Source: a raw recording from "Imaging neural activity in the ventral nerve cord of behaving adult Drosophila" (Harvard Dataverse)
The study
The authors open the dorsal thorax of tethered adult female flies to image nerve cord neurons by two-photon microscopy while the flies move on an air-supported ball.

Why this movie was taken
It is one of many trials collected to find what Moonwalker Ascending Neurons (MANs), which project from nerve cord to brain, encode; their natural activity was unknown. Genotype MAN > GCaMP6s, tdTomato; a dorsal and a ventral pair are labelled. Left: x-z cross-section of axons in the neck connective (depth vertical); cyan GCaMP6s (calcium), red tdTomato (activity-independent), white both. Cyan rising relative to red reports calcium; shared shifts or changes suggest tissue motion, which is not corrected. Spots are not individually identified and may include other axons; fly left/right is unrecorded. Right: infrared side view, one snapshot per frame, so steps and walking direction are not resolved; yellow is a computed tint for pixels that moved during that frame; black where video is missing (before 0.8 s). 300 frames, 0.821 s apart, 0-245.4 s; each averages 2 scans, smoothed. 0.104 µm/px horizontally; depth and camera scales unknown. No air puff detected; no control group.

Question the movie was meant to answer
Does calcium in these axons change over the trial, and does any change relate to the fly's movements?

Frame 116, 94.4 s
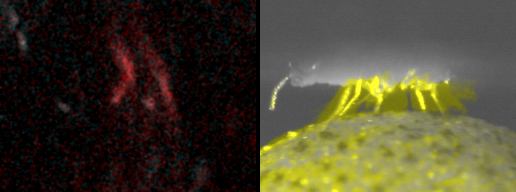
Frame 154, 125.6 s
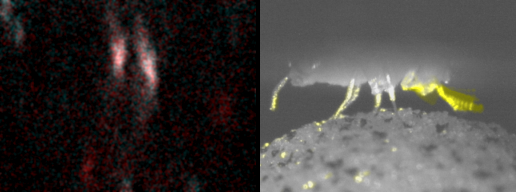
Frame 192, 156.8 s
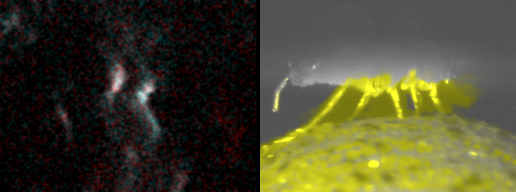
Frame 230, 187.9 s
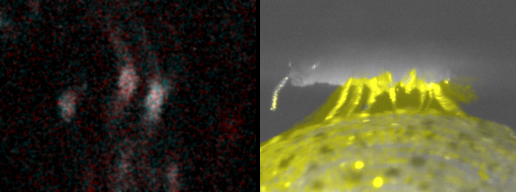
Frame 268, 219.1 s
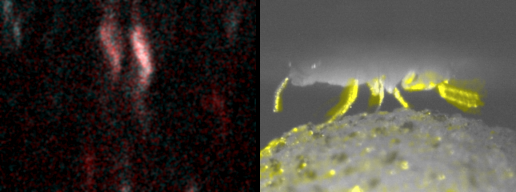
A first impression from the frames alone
One averaged frame appears to catch the calcium surge between its two scans: the upper copy of the pair is tdTomato-rich to balanced, the lower copy GCaMP6s-rich. At 146.9 s the pair appears twice, stacked in depth. Background says each frame averages two scans, so these are probably the same two axons before and after a tissue jump. In the contact sheet the shallower copy leans to tdTomato and the deeper copy clearly to GCaMP6s, in both axons. If so, most of this step occurred within roughly 0.4 s, faster than the notes' one to two seconds, and coincided with a mechanical shift of the connective. Stronger scattering of green light with depth should lower GCaMP6s in the deeper copy, the opposite of what is seen. This would tie the onset of ascending signalling to a single body action. Alternatives: two different axon pairs, or the two channels displaced differently by smoothing.

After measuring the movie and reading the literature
One blurred frame straddles a nerve calcium rise
A movie frame that averages two scans shows the same two nerve fibres twice because the tissue jumped, and the two copies differ in calcium colour, most likely because an ordinary calcium rise fell between the scans.

The decisive tests could not be run: the raw scans, ball velocity and full-rate leg video are unavailable, so scan order, scan interval and any body action are untested.

What is seen is clear. The nerve cord shifts as the fly moves, and each displayed frame averages two scans, so a shift between scans shows the same axons twice. At 146.9 s both axons (2 of 2) differ between copies: GCaMP6s/tdTomato is 0.67 and 0.80 in the shallower copy, 1.20 and 1.43 in the deeper. The copies share a spacing of 30-31 px and overlap in the same rows with different ratios. Averaging produces the doubling itself, but averaging two scans of equal ratio should not produce a colour difference, and changes of gamma, threshold or black level do not remove it. Frame 179, doubled 0.8 s earlier, has equal ratios.

In this movie the three largest contrasts among 67 doubled frames (207, 180, 290) all fall on calcium rises; 41 doubled frames at steady ratio stay at or below 0.31 log units, against 0.65 here. In frame 290 the greener copy is the shallower one, so colour follows the rise rather than depth. The best explanation, about 85% likely, is that calcium rose between the scans in one axon pair, probably the dorsal MANs.

The limits matter. A clear contrast occurs in only 6 of 21 doubled rise frames: 3 of 6 here, 3 of 7 in 170521_fly4_1613, 0 of 5 in 170517_fly1_1629 and 0 of 3 in 170521_fly4_1641. Steady doubled frames in those other movies reach 0.46-0.53, and frame 68 here shows 0.41 and 0.19 in its two axons without a rise. The ventral-axon control in 1613 helps in frame 7 but is not clean elsewhere. The claim is therefore for frame 180 and a few like it, not for doubled frames in general.

The reader's further steps are weaker. The change is about 0.6 of the step between neighbouring frames but under half of a burst already building from 143.6 s. The 0.4 s interval is assumed; Methods give 6-9 Hz. Common GCaMPs rise to half in about 100 ms in pyramidal cells, so either interval is ordinary. Doubling is no commoner at rises (21 of 104) than overall (223 of 1200), so no special link to a tissue jump is shown.

The nearest paper is the source, PMC6197219, which already reports paired dMAN transients during six-leg pushing; PMC10076225 also reports MAN encoding of pushing. What remains new is a display curiosity.

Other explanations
- Two different axon pairs (dorsal and ventral), about 5%. For: four labelled axons exist, and in fly 4 the dorsal pair turns cyan above a red ventral pair. Against: there the ventral pair is more widely spaced (about 50 against 39 px in 1613), here both copies are 30-31 px apart; still frames show one bright central pair.
- A different stretch of axon, with a different expression ratio or depth, about 6%. For: frame 68 gives 0.41/0.19 at steady ratio, and steady contrasts reach 0.46-0.53 in other movies. Against: in this movie 41 steady doubled frames stay at or below 0.31, frame 179 is equal, and the mean lower-minus-upper bias is only 0.035 +/- 0.018.
- Channel misregistration, smoothing or display scaling, about 2%. Against: copies are tens of pixels apart and the contrast survives offset, gamma and threshold changes. The 1.15-px channel offset in frame 180 is larger than in frames 179, 181, 183 and 189 but small, and two differently coloured copies would give one.
- Other causes, about 2%.
- One body action causes both tissue jump and rise: cannot tell. The paper ties dMAN events to six-leg pushing, but doubling is not enriched at rises.

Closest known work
Nearest: PMC6197219 (opened in parts): same neurons and dataset, paired dMAN transients linked to pushing. Left as new: only that one averaged frame displays a between-scan step, a display matter rather than a biological result.
- PMC10076225 (opened in parts): MANs encode treadmill pushing and backward walking, more weakly forward walking; no sub-frame analysis.
- PMC10060165 (opened in parts): most widely used GCaMPs have half-rise times of the order of 100 ms for single spikes in pyramidal neurons; a rise within one scan interval is not surprising. Different cells.
- PMC7318612 (opened in parts): axial-motion correction in two-colour imaging in mice; same class of problem, no doubled-copy readout.
- PMC6201912 (not opened): motion within a raster frame.

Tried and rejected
- Enrichment of doubling at rises: none in any of 4 movies (21 of 104 against 223 of 1200; Fisher p 0.34-0.80).
- Contrast at rises in the other movies: present in 1613, absent in 1629 and 1641.
- Contrast against surrounding ratio change: weak (rho 0.26, 0.35, 0.34), absent in 1641 (0.07, p 0.61).
- Doubled falls: only 3 frames, contrasts 0.04-0.13, so decays are uninformative.
- Depth bias: +0.035 +/- 0.018 log units in main, slightly in the direction of the finding but far too small.
- Ventral pair as internal control in 1613: helpful in frame 7 (0.68-0.80) but not clean; ventral components vary 0.52-0.93 in frame 6 and 0.16-0.54 in frame 209, where copies and axons overlap. My first draft leaned on it too heavily.
- Lateral spot in frame 180: ratio 0.86, against 0.73-0.92 in frames 177-183 where detected, but only one copy is visible, so it cannot compare scans.
- Largest one-frame rise (frame 125, +1.4 log units) is not doubled.
- The automated pair finder has false positives and was checked by eye only at selected frames.

